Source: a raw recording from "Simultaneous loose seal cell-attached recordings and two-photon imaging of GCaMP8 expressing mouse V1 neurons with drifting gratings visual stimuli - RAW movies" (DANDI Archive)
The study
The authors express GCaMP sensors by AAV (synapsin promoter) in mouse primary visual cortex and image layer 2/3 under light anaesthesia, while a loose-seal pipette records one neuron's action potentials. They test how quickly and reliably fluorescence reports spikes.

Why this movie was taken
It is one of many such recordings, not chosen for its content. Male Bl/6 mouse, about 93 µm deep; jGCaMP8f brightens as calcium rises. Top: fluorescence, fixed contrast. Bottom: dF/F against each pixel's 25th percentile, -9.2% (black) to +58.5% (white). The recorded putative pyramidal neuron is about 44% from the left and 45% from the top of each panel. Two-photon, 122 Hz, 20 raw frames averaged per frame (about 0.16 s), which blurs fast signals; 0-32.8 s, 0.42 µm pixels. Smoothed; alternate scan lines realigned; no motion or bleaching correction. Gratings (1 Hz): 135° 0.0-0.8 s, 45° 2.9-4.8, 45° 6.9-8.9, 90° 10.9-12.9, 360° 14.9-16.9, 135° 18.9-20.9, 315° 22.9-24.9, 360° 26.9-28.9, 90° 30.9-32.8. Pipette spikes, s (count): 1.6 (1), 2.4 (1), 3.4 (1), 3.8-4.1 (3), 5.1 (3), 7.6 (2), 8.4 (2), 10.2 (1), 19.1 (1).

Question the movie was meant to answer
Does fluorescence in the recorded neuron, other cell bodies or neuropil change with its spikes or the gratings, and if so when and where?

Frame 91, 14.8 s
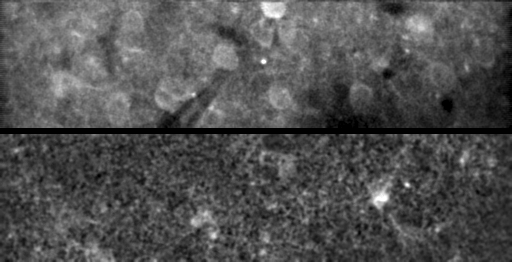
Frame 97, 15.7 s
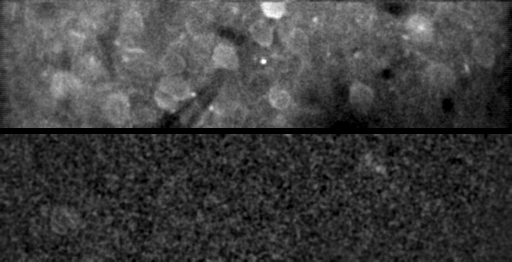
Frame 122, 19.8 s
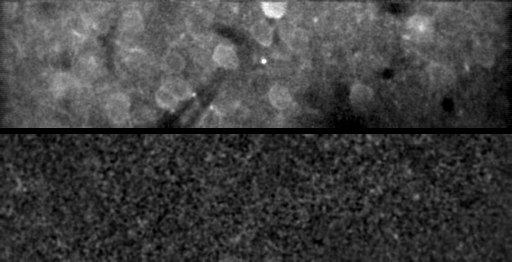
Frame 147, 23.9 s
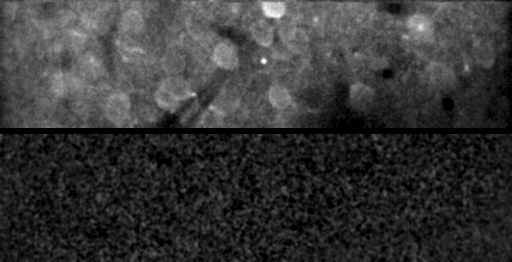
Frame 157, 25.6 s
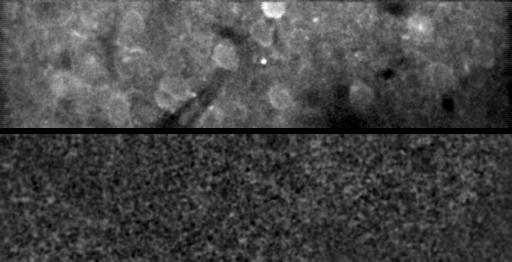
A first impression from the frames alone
The same set of puncta, with the adjoining somas, seems to recur in similar order in two spontaneous episodes 15 s apart. Seen: at 13.9 s one punctum right of the round gap flashes, and by 14.8-14.9 s a second one slightly up and left of it is lit, with a row of puncta near the upper right edge and a weak rise in a soma beside the bright top cell. At 29.0 s a punctum at apparently the same first site is lit, and by 29.8 s the second site, the far-right row and the soma pair are lit. The second site also seems lit at 4.1-4.6 s. The notes treat these as unrelated puncta. Inference: they may be boutons of one axon, perhaps of a soma in the pair, or a small ensemble that reactivates in a preferred order. Positions were matched by eye and only two episodes exist.

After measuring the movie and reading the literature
Five scattered dots share one signal: probably one axon
In one 33-second recording from one mouse, five tiny spots up to 158 µm apart in visual cortex brightened and dimmed together, as release sites along one nerve fibre would, while a repeated firing order and a shared group of cells were not shown.

What failed comes first. The suggested order of firing was not shown. Lags between sites average 0.29 frame, no more than zero lag would give (p 0.42), and ranks do not agree between episodes. Half-rise and centroid times do agree (rho 0.72 and 0.84), but peak times disagree (-0.71), so with two episodes and 0.16 s frames the matter is unresolved rather than disproved. The first site to flash, beside the round gap, fires before the others in 2 of 2 episodes, but is otherwise uncorrelated with them and was chosen by eye. Of three somas active in these episodes, only 1 of 3 rises in both.

What holds is the identity of the sites. Those listed return to within about 1.5 pixels (0.6 µm) after registration, with one exception, C2 in frame 91. They are real brightenings: 156 positive events against 1 negative.

The spots also behave differently from the reader's account. They are not silent between the two episodes. Five sites (B, C1, C2, E and H) rise and fall together all clip. With the episodes removed and neuropil, motion and grating timing regressed out, 10 of 10 pairs correlate at 0.35-0.68, above the 99.9th percentile (0.31) of 360 puncta. Fast fluctuations alone give 0.35-0.55 in 10 of 10 pairs. Partners picked in one half of the clip were recovered in the other, although E and H only just pass the stricter threshold in one split.

I infer, at about 70%, that these are boutons of one axon. That cause is untested: no shaft is visible, noise-corrected correlations range from 0.53 to 1.10, E is the weakest member, and several axons driven alike would look similar. The two 'reactivations' would then be its two largest rises, which reach 39% and 45% in grey periods against 8-19% in the other six. Both followed gratings, so some stimulus influence is not excluded. The upper-left soma is the best of 13 as a parent, but this weakens once its neighbour is removed.

Averaging 20 frames hides order and can merge close events. It cannot single out five sites among 360 treated alike; nor can slight smoothing, a per-pixel baseline or shifts below 0.25 px.

This is 1 movie of 1 mouse. Distant correlated puncta appear in 3 of 3 other movies opened and in no shifted control, though unsorted by type. The nearest paper I opened, PMC12488484, already shows boutons on one visible axon sharing most transients, with exceptions. What is left as new is this one instance. The deciding tests are the 122 Hz traces, the cell's other movies and tracing in depth.

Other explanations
1. Several axons or spines with common drive (about 22%). FOR: raw group signal follows global neuropil (r 0.61); noise-corrected r for E pairs is below 1. AGAINST: survives regression of neuropil, stimulus and motion, and high-pass filtering. Correlation alone cannot separate this from one axon.
2. An ensemble that reactivates in order (about 4%). FOR: A leads in 2 of 2 episodes; half-rise and centroid ranks agree. AGAINST: lag ranks rho 0.0, peak ranks -0.71, A uncorrelated with the set, 2 of 3 active somas appear in only one episode.
3. Processing or motion (about 2%). Averaging 20 frames (0.16 s) could merge events that are separate at 122 Hz and hides order, so it could inflate co-activation within a frame; it cannot create co-fluctuation specific to 5 sites among 360 treated alike, nor across many frames. The 0.8 px smoothing reaches only a few pixels, while sites are 12-158 µm apart. The 25th-percentile baseline only rescales each pixel. The sites lie on different scan rows. Shifts at most 0.25 px; static bead -0.7% and +1.4%. One optical plane and a 33 s excerpt limit what axon is visible and leave only two large episodes.
4. Grating locking of the two large rises (about 2%). FOR: the two largest grey-period peaks (39% and 45%, against 8-19% in the other six) both follow gratings, and the rise starts during them. AGAINST: different directions (90° and 360°) and delays of about 1.9 and 1.1 s; set correlation survives stimulus regression. With one or two trials per direction this is not excluded.

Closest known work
Nearest: PMC12488484 (opened by passages). Corticostriatal boutons on one anatomically visible axon share most calcium transients, with bouton-specific exceptions. Same: separate boutons sharing a signal. Different: awake mouse striatum, axon seen directly, GCaMP6s. Left as new: only this instance, five sites in V1 layer 2/3 under jGCaMP8f with the axon inferred.
PMC13476559 (opened by passages): dLGN boutons in mouse V1; nearby boutons have similar preferences, consistent with the same axon. Different: tuning rather than moment-to-moment signal.
PMC10060165 (opened by passages): source paper, somatic analysis.
PMC8376248 (abstract only): recurring ensembles of layer 2/3 somata. Different: cell bodies, awake, many events.
PMC4338011 (abstract only): anaesthesia raises spontaneous pairwise correlations in V1; supports rival 1.

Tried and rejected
A as leading member: uncorrelated, n=2. Fixed order: lags, ranks and peaks disagree. Whole-field recurrence: the two episodes match better than most window pairs (r 0.36, top 3.7%), but the strongest matches are pairs mostly within gratings; 8 shared sites against 1.7 expected. Motion or focus. Stimulus regression does not remove the correlations. F as a core member: outside-episode r at most 0.23. Noise-corrected r of a check replaced by the less biased estimate of a check. Parent soma not established. Literature searches: checks. Not run because not possible: 122 Hz traces, other movies of this cell, tracing an axon through depth.

